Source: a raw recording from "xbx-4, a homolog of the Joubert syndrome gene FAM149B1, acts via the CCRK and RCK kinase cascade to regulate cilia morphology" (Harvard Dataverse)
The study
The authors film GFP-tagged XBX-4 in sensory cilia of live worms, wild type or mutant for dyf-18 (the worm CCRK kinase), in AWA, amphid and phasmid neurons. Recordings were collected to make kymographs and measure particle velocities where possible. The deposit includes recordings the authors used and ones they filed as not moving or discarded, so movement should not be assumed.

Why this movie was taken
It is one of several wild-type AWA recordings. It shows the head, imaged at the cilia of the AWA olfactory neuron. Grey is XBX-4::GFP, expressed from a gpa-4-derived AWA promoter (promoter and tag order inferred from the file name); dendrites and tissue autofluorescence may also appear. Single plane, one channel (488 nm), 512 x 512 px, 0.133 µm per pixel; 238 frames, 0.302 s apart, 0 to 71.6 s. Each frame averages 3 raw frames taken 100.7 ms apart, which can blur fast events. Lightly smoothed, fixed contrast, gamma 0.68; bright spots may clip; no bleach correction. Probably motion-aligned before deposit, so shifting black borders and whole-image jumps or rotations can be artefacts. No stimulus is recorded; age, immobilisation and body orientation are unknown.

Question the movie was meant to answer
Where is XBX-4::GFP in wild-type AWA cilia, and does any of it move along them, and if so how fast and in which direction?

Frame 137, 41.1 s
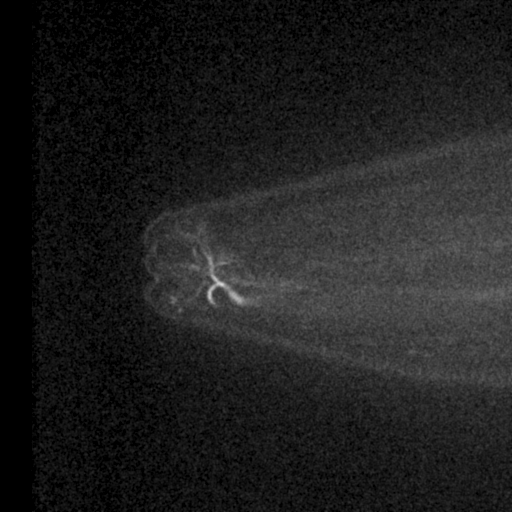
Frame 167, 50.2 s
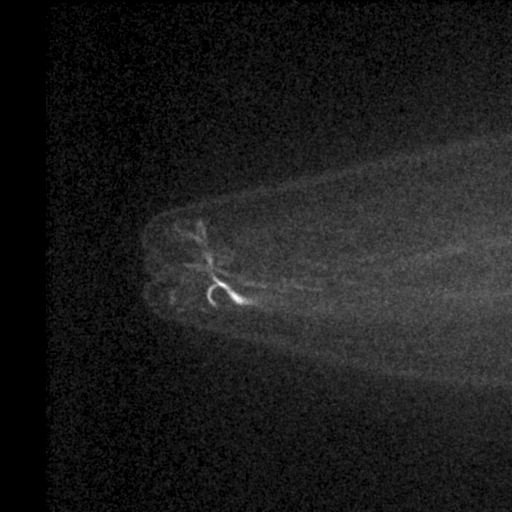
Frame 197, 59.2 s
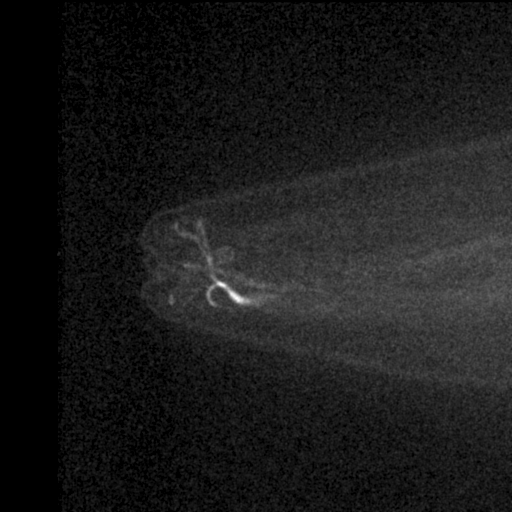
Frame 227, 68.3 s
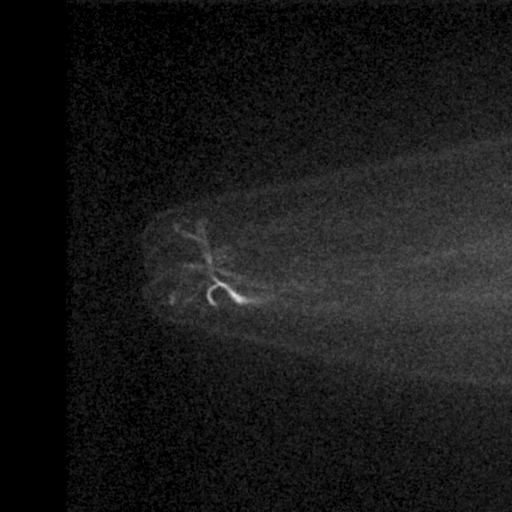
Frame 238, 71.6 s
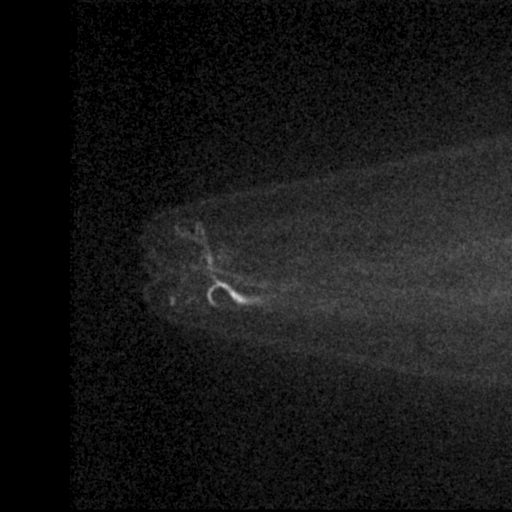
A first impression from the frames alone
A moving fraction of XBX-4 travels outward from base to branches at an IFT-like speed, on top of a large standing pool. Seen in this movie: earlier notes tracked a bright XBX-4::GFP pulse leaving the stalk and advancing at about 0.7 to 0.9 µm/s. Weaker outward shifts of 0.7 to 1.1 µm/s recur earlier, for example near frames 56 to 65. The contact sheets are too sparse to show the motion independently. Established: kinesin-2 trains in other worm cilia move at roughly 0.75 to 1.3 µm/s. Inference: some XBX-4 rides anterograde trains while most is retained or exchanges slowly. The background explicitly leaves movement open, so this answers its main question.

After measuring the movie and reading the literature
XBX-4 moves outward along AWA cilia
In a worm smell neuron, some of a Joubert-syndrome-related protein moves outward near the cilium's branch point at just under one micrometre per second, the usual pace of the cilium's own transport system.

Three tests the full claim needs could not be run: co-movement with an IFT marker, a kinesin-2 mutant, and photobleaching recovery. One that could, whether a pulse feeds both branches, came out against.

The AWA cilium here shows a bright XBX-4::GFP stalk, a junction, a short hook and a longer branch. The reader proposed that some XBX-4 travels outward over a steady background.

The outward motion is real. A blind search found 4 outward and 0 inward runs on the hook path and 8 outward and 0 inward on the longer-branch path, against 1 outward run on four flank lines; the paths share their first part, so runs are partly counted twice. Outside the focus-change period 3 and 4 remain. Whole-movie speeds are 0.90 µm/s (0.85-1.05) and 0.85 (0.75-0.95), over three times the shuffled level and unchanged without my registration. The named pulse, frames 200-211, moves at 0.8-0.9 µm/s and beats 200 of 200 shuffles, though frames 199-214 alone fall just under the limit of a second test and an inward ridge there also passes its limit. The case rests on the whole movie.

The extent is narrower than stated. The stalk and the far longer branch give no outward signal. Strictly beyond the junction, 3 runs on the longer branch lie outside the focus period, and none on the hook. 'From base to branches' is therefore not shown as one journey. Stalk brightening at frames 150-155 and 175-176 looks like focus change.

The motion is clear in 2 of 5 other movies: wt_049 (6 outward, 0 inward) and dyf-18_005 (14 outward, 2 inward). It is weak in wt_052 (4 to 1), absent in wt_058, and untestable in dyf-18_041. One dyf-18 animal thus shows it; no comparison of genotypes is made.

Frame averaging cannot create travel between frames, and the two clearest other movies are not listed as averaged. Speed and direction fit carriage on anterograde IFT trains; that is inference. A known IFT protein in AWA moves mainly in the stalk and very rarely in branches (PMC11593760), an unresolved mismatch. Whether most XBX-4 is retained is untested. Small inward peaks occur in some analyses, and inward pulses below about 5% of local brightness would be missed.

The deposit record says it holds kymographs and particle velocities of XBX-4::GFP in AWA. The paper could not be opened. So the movement is real in kind, expected, and already measured by the authors; nothing clearly new is left.

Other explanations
1. Residual motion or alignment artefact, 4%. For: jitter of about 0.3 px per frame. Against: raw and re-registered data agree, and a rigid shift does not travel the same way along a hook and a branch.
2. Focus change sweeping a tilted cilium, 6%. For: stalk steps at frames 150-155 and 175-176, and several runs fall in frames 140-182. Against: 3 and 4 outward runs, 0 inward, remain outside that period.
3. Diffusion out of the stalk, 3%. Against: directed excess, little inward.
4. Vesicles or autofluorescent particles, 2%. Against: confined to the path, repeated.
5. Raw-data processing: three-frame averaging blurs a 0.9 µm/s particle by about 0.27 µm per frame but cannot make it travel between frames; wt_049 and dyf-18_005, not listed as averaged, show it too. Smoothing, gamma and 8-bit scaling act alike in both directions. Authors' alignment: see 1.
Independent of cause, return transport is not excluded: injected inward pulses of 5% local brightness gave only 0.032 in this movie, 10% gave 0.12-0.13, and 3% was barely visible (0.008-0.012); in the dyf-18_005 loop even 5% was invisible (-0.001).

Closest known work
Nearest opened: PMC11593760 (passages read): OSM-6::split-GFP movement in AWA, in the proximal stalk and very rarely in thin branches, abolished in kap-1; osm-3(ts) after upshift. Same neuron and kind of movement; differs in protein and in where it is seen. Left over: that XBX-4 moves too, which the source record already covers.
PMC8692433 (source, could not be opened): same protein, neuron and measurement per its record.
PMC11043347 (passages read): single-molecule kinesin-2 and cargo entry in C. elegans chemosensory cilia; other proteins.
PMC9391949 (passages read): XBX-4 regulates DYF-18; AWA shape; no XBX-4 motion in passages returned.
PMC13126320 (passages read): xbx-4 behaviour; no transport in passages returned.
PMC8500422 (abstract only): mammalian CCRK in ciliary trafficking.

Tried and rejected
A single pulse feeding both branches: tested on post-junction segments, not supported (0.058 against 0.068). First registration failed on a library argument, replaced by one checked on a known shift. Stalk brightness jumps as bulk entry: rejected as focus. Far longer branch: nothing above shuffle outward (its best peak, inward at -1.6 µm/s, 0.029, is just over 0.025). Wild-type versus dyf-18 speed: not claimed, one testable mutant. dyf-18_041 as a repeat: flank controls fail. 'Absent beside the cilium' and 'no inward signal' from my first draft were too strong and have been narrowed.

